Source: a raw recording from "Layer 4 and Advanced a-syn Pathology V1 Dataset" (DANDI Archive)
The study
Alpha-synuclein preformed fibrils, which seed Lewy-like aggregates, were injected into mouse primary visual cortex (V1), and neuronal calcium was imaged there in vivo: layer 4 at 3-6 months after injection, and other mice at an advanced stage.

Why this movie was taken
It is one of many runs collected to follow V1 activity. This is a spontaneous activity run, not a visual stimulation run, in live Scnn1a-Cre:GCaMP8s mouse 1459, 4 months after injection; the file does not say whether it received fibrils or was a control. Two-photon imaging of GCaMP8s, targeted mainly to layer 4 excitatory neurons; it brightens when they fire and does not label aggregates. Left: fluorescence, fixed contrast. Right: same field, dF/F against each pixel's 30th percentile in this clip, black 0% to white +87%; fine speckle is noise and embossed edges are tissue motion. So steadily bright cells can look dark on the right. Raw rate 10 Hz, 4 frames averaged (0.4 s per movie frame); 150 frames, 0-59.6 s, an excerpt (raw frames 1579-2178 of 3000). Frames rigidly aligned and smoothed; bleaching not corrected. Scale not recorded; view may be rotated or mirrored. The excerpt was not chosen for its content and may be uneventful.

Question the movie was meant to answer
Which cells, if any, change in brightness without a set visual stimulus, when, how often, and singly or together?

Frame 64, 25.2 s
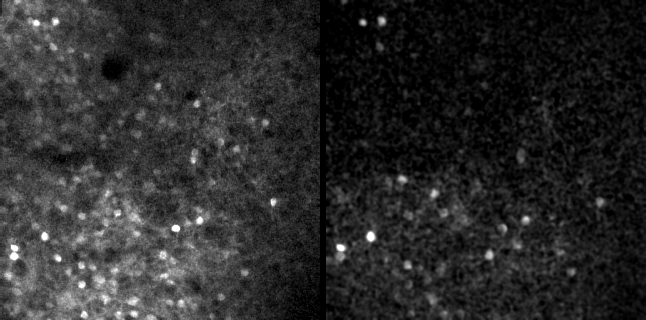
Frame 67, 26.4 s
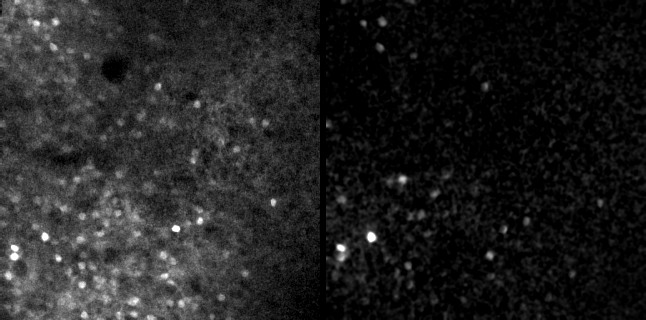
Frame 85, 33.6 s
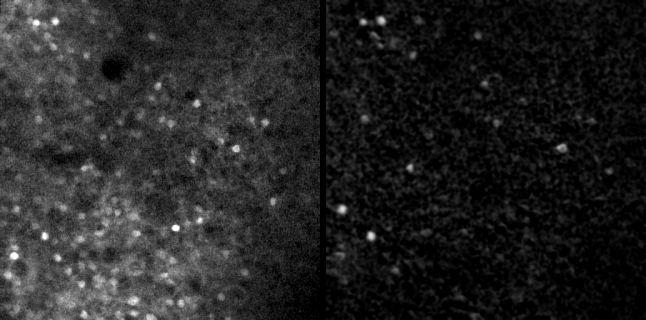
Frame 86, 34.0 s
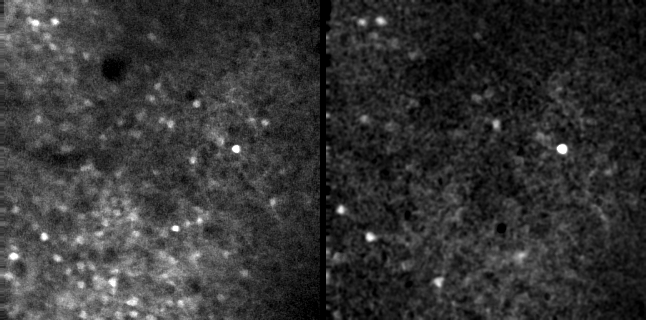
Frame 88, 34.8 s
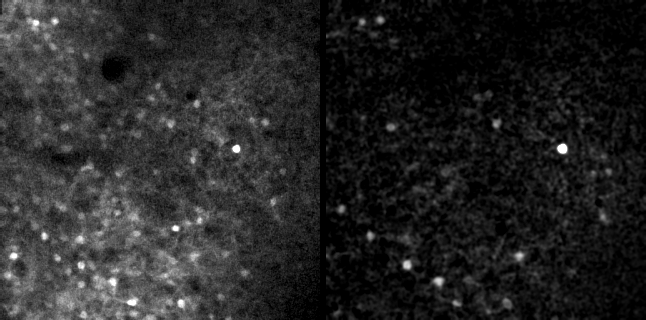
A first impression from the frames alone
One neuron ramps before each neuropil lift and usually outlasts it. Seen: a dense-region neuron climbs from 24.4 s before the 25.2 s lift. The sparse-region neuron is up at 33.6 s before the 34.0 s lift and builds from 49.2 s before the 50.0 s lift. Another dense-region neuron climbs from 40.4 s before the local lift at 42.4 s, and two somata join at 56.0 s before 56.8 s. Several leaders stay high for seconds after the haze has gone. Established: recurrent excitation can amplify local firing, and common input can reach the most excitable cells first. Inference: these cells could be early, low-threshold members of each event. The pattern was picked after the fact, and single-cell ramps are common in this run, so chance is a serious rival.

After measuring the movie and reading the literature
Early-bright neurons before haze rises match chance
In a mouse's visual cortex, at least one cell was brightening just before 4 of 5 rises in the background glow, but that is as often as before any other moment, so nothing here marks these cells as triggers, although a single true trigger per rise could have been missed.

First, what counts against the claim and what could not be done. At least one early cell precedes 4 of 5 haze rises, but so it does before 80% of all frames in the movie. The test that would settle it, all 3000 raw frames at 10 Hz, was not available, and mine cannot detect a single leader per event: planted singly they were found 0% of the time, in pairs 65%, in threes 100%.

Seen: haze rises of 6-14% at 25.2, 34.0, 42.4, 50.0 and 56 s. The named layer 4 cells do brighten near them, but their lead is uneven. Cells lead their own surroundings clearly at 2 of 5 rises: 25.2 s (one climbs from 24.0 s, another is about 0.4 s ahead) and 56 s (three cells 0.3-0.7 s ahead). At 34.0 s the named cell rises with its surroundings. At 50.0 s its build-up began in an earlier haze rise, so order is ambiguous. The 42.4 s 'leader' belongs to an earlier haze rise peaking at 41.2 s. Leaders number 5, 2, 0, 2 and 3, not one.

Chance: leaders per lift are 2.4 against 2.2 expected (p=0.39). In none of five other movies do they exceed chance. Pooled over 38 lifts there are fewer than expected, 2.55 against 3.83, but planted leaders are also missed in that pool, so this deficit probably reflects choosing moments just after a trough and is not evidence that leaders are absent.

What does exceed chance is rising together: 12.6 somata per lift against 6.6 pooled, p=0.0002, still 8.5 against 5.9 with extra haze subtraction, although then only the main movie and two of five others pass p<=0.05 individually. Soma and neuropil changes correlate best at zero lag in 6 of 6 movies, and a planted one-frame lead moves that peak.

Outlasting is ordinary: 10 of 28 rises at lifts last over 2 s, against 30% elsewhere, and two plateaus are clipped by the display cap. The 34 s event coincides with a probable small plane shift. Averaging four raw frames blurs any order finer than 0.4 s.

Inferred: individual firing plus shared input or state changes. The cause was not tested, and the fibril status is unrecorded. The nearest opened paper, PMC5519560, already describes coherent V1 neuropil read as shared input; nothing supported remains new. Leader cells in culture (PMC3704672, abstract only) are the same cells each time, which is not shown here. The claim covers this mouse's 60 s excerpt and five other clips only.

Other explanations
1. Common input or state change reaching soma and neuropil together: supported by lag-0 peak and excess coincident rises. About 75% as cause of the lifts; inferred, no input, behaviour or LFP was measured.
2. Low-threshold early members with recurrent amplification: for, cells 4 and 3 (25.2 s) and 7, 21, 9 (56 s) lead their rings; against, no excess over shifted times, cells 0 and 21 do not lead their rings at 34 and 42.4 s, no excess in 5 other movies. Not excluded, since one leader per lift is undetectable. About 7%.
3. Neuropil bleed or misassigned onset: ring and soma rise together at 33.6 s and 40.4-41.2 s, and 56.0 s is already lifted. About 60% as contributor.
4. Tissue motion or plane shift: possible at 34.0 s only; residual in-plane shift <=0.5 px. About 25% as contributor there.
5. Fibril-driven hyperexcitability: untestable; injection not recorded.

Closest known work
Nearest opened: PMC5519560 (passages): mouse V1 layer 2/3 two-photon; neuropil coherent over the field, read as shared input, with variable somata. Differs: gratings, OGB/GCaMP6s, layer 2/3; passages read show no leader analysis. Left as new after it: nothing supported; the layer 4 spontaneous version of coincident soma and neuropil rises is expected.
PMC9950142 (passages): neuropil calcium follows LFP by about 0.13 s in anaesthetised S1; a delay finer than our frame. Differs: anaesthesia, no leader test in passages read.
PMC8643497 (passages): fibril-seeded mice, S1 layer 2/3, raised spontaneous activity and whisking synchrony. Differs: area, layer, no onset order in passages read.
PMC5955878 (passages): V1 cells and neuropil begin to fall seconds before absence seizures. Differs: suppression, seizures.
PMC3704672 (search abstract only, not opened): leader neurons that consistently fire first in cultured rat networks. Same idea; differs: same cells lead repeatedly, in culture.

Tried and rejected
- Fraction of lifts with a leader: ceiling-limited (about 80% by chance), so leaders per lift and planted leaders were added.
- Pooling six movies to gain power failed: planted leaders still undetected because baseline counts fall below the null.
- Circular shifts in a check wrapped the clip ends; one early lift in mouse 1152 gave a spurious 29 leaders. A check removes wrapped windows.
- Post-lift 'followers' in the main movie: 2.4 vs 4.5 at x0.7, below chance (p 0.98); pooled at chance.
- Automatic lifts picked 41.2 and 52.8 s, not 42.4 s, so the reader's times were tested too.
- A check failed (overwritten file); rerun as a check.
- Processing: 4-frame averaging can merge or smear onsets under 0.4 s and make a late start in one frame look like an early small step; two-photon single-plane imaging cannot exclude out-of-plane light in the haze; the fixed display cap clips some somata; the per-pixel 30th-percentile panel was not used for measurement; the 60 s excerpt gives only 5 lifts.

